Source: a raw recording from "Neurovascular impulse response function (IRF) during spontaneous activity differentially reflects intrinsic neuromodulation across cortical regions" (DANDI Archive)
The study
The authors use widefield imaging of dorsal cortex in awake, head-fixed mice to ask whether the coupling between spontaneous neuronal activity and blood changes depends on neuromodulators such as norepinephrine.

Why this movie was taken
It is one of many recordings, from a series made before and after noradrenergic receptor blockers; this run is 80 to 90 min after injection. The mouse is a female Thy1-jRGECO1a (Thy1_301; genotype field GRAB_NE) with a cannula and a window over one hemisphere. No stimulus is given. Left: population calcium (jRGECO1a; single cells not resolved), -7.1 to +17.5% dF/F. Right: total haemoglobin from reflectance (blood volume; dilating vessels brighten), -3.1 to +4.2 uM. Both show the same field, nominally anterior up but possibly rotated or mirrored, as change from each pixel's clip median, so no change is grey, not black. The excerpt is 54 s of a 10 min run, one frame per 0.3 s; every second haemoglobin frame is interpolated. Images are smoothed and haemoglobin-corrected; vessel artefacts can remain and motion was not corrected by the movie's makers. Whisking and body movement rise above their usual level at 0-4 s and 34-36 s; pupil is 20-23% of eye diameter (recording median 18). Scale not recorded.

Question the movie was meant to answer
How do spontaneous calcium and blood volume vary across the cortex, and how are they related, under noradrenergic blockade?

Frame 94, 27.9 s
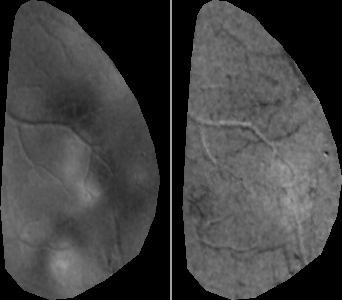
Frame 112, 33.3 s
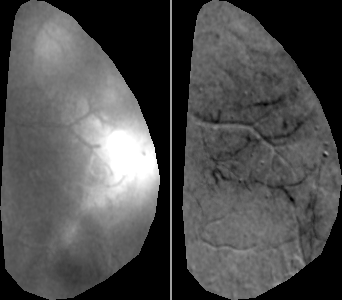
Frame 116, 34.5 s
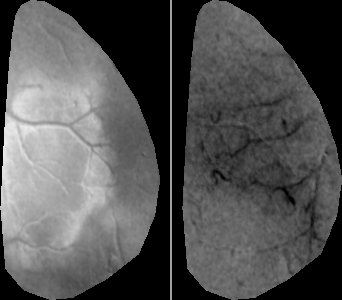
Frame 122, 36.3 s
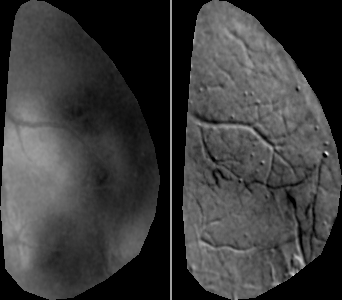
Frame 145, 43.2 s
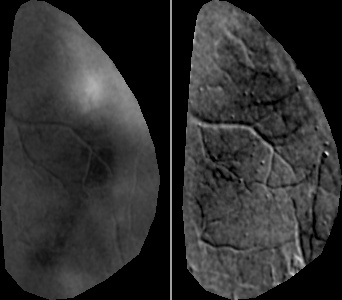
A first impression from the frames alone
The strongest lateral burst is not followed by lateral dilation, and blood volume there later falls. Seen: lateral calcium passes the top of the range at both 12.3 s and 33.3 s. After the first, lateral arteries are strongly raised (13.8-16.8 s). After the second they regain only a little by 36.3 s, and lateral-margin volume is among the lowest in the field at 38.4, 39.9 and 41.4 s, well past the lag seen elsewhere. Established: local activity usually dilates arterioles after about a second or more. Inference: the vascular gain of a burst may depend on burst history (the first event had several bursts before it), on silence afterwards (lateral cortex was quiet from 36.6 s), on starting tone, or on a competing constrictor around movement at 34-36 s. It suggests that summed firing minus subsequent silence predicts volume better than burst size.

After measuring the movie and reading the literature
A large brain-activity burst without a blood-volume rise
In one mouse given noradrenaline blockers, two large bursts of activity in the same patch of cortex had opposite sequels, blood volume rising after the first and falling after the second, and the second is about what the slow drift of local blood volume already under way would give, with no need for a special mechanism.

What cannot be settled comes first. This is one pair of bursts in 54 s of one mouse. A calcium kernel could not be validated on it, since circularly shifted calcium often does as well, and the full run, sleep state and vessel diameters are unavailable.

Cortical activity usually raises local blood volume a second or two later. The first reader saw two big lateral bursts with opposite sequels, and the pixels agree. After 12.3 s, blood volume in the burst core rose from 0.64 to a peak of 2.86 uM; after 33.3 s it went from -0.40 to -0.78, then -1.67 uM. Lateral arteries did the same, and at 38-41 s the lateral margin was lower than about 86-92% of the field. Removing the whole-field signal reveals no delayed rise.

'Strongest' needs qualification. The second burst was brighter and wider, though clipped, but brief; the first was a doublet with about twice the summed calcium. Nor is it unique: of six lateral bursts here, only two were followed by a clear local rise.

The best account is dull. Local blood volume drifts slowly. Its level and slope, fitted on burst-free times of the clip, predict a change of -0.32 uM at 33.3 s; -0.30 was observed. On average bursts still add volume in 5 of 5 clips, by 0.04 to 0.33 uM, so coupling is present but often smaller than the drift. Between the two blockade clips of this mouse, level and slope transfer (R2 0.52 and 0.53); burst peak, integral and calcium history do not (-0.25 to 0.06). The reader's suggestion that later silence matters is therefore supported only within clips (R2 0.07 to 0.21); its mention of starting state fares better.

Several measurements speak against me. Drift direction alone matched the later change in just 53 of 86 and 59 of 119 bursts. Trained on the other clip, level and slope predict only -0.03 at 33.3 s, and with raw blood volume they predict a rise. Level predicts change partly through regression to the mean.

A large medial burst at 34.8 s may also have suppressed lateral cortex: 3 of 3 such events in this mouse fit, but one lateral fall began first, baseline shows none clearly, and a second mouse is inconsistent.

The source abstract reports response-function failure at high arousal, a different situation; the paper was not found. Slow vascular fluctuation hiding coupling is published (PMC12715225). Whether this drift is vasomotion or neural is untested. I score it a real, ordinary example.

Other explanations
1. SUMMED CALCIUM INCLUDING LATER QUIET (the reader's main idea; about 25% as a contributor). For: within the two clips, prior and following calcium raise R2 from 0.07 to 0.21 and move the 33.3 s prediction from +0.18 to -0.10; local kernels trained outside 33-43 s predict -0.31 in the core (observed -0.30) and -0.25 at the margin (-0.16), though about 0 over all lateral cortex (-0.22). Against: the same terms do not transfer between clips (R2 -0.25 and 0.06), lateral quiet (-6.2) also followed 12.3 s, and shifted calcium does as well.
2. LATERAL SUPPRESSION OR CONSTRICTION AROUND THE LARGE MEDIAL BURST at 34.8 s (about 20% as a contributor). For: 3 of 3 such events here under blockade; lateral-minus-medial HbT -1.26 uM (random-time fraction 0.002), lateral calcium -3.9%. Against: lateral HbT alone -0.70 (fraction 0.15), and medial HbT rose (+0.57), inflating the difference; in the other clip lateral HbT fell about 3 s before the medial burst; not in baseline, inconsistent in mouse 307; post hoc.
3. STARTING TONE ALONE (about 10%). Level transfers modestly (R2 0.15 and 0.36) but predicts +0.23 at 33.3 s.
4. HISTORY-DEPENDENT VASCULAR GAIN (about 5%). No residual is left to explain: +0.02 uM at 33.3 s. Not directly testable with so few events.
5. ARTEFACT (about 5%). Edges emboss around movement (33.6-36.9 s) and the field mean dips about 0.6 uM; but the fall lasts to 42 s, in arteries and parenchyma and with the field mean removed. Per-pixel clip-median subtraction shifts only the zero, not changes; interpolated haemoglobin frames and smoothing are far faster and finer than the effect; calcium clipping affects ranking only. Excerpting could have made the contrast look special: the pair was picked by eye from 54 s of 10 min.

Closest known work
Nearest: PMC12715225 (opened, passages), anaesthetised rats: about 0.1 Hz vasomotion largely independent of neural activity limits kernel prediction of HbT. Same: slow vascular fluctuation masks coupling. Differs: anaesthesia, electrodes, no NE blockade. Left as new: only that an example is seen in one quiet mouse under NE blockade; whether this is vasomotion is untested.
PMC4922613 (opened, passages): awake mouse visual cortex; blood volume is the sum of local stimulus-driven and larger global, pupil-linked fluctuations. Differs: theirs is global; this mismatch remains after removing the field mean.
PMC9235295 (opened, passages): spontaneous cerebral blood signals follow firing smoothed over about 3 s, so sum rather than peak matters. Differs: fUSI and spikes; in our two clips the integral did no better than the peak across clips.
PMC7758068 (opened, passages): sleep in head-fixed mice brings large low-frequency HbT oscillations, and quiet mice often sleep. Relevant, but no sleep scoring here.
PMC12361817 (search hit, not opened): vasomotion at 0.05-0.25 Hz in awake mice.
PMC10592480 (search hit, not opened): pan-cortical neuronal and haemodynamic mapping in awake mice.

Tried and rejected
Removing the field mean to find a hidden delayed rise: none. Arteries versus parenchyma: both fell or stayed low. Linear kernel as a decisive test: held-out r 0.89 in the core locally, but block cross-validation did not beat circular shifts. Calcium history as predictor: better within clips, no transfer between them. Burst size: weak in this mouse, better in mouse 307 (rho 0.54). 'Falling limb' as a simple sign rule: 53 of 86 and 59 of 119, so weak. A general medial-burst effect: not at baseline, inconsistent in mouse 307. The 'same mask 0.25' printout in a check was my coding error (erosion with zero iterations), not used.

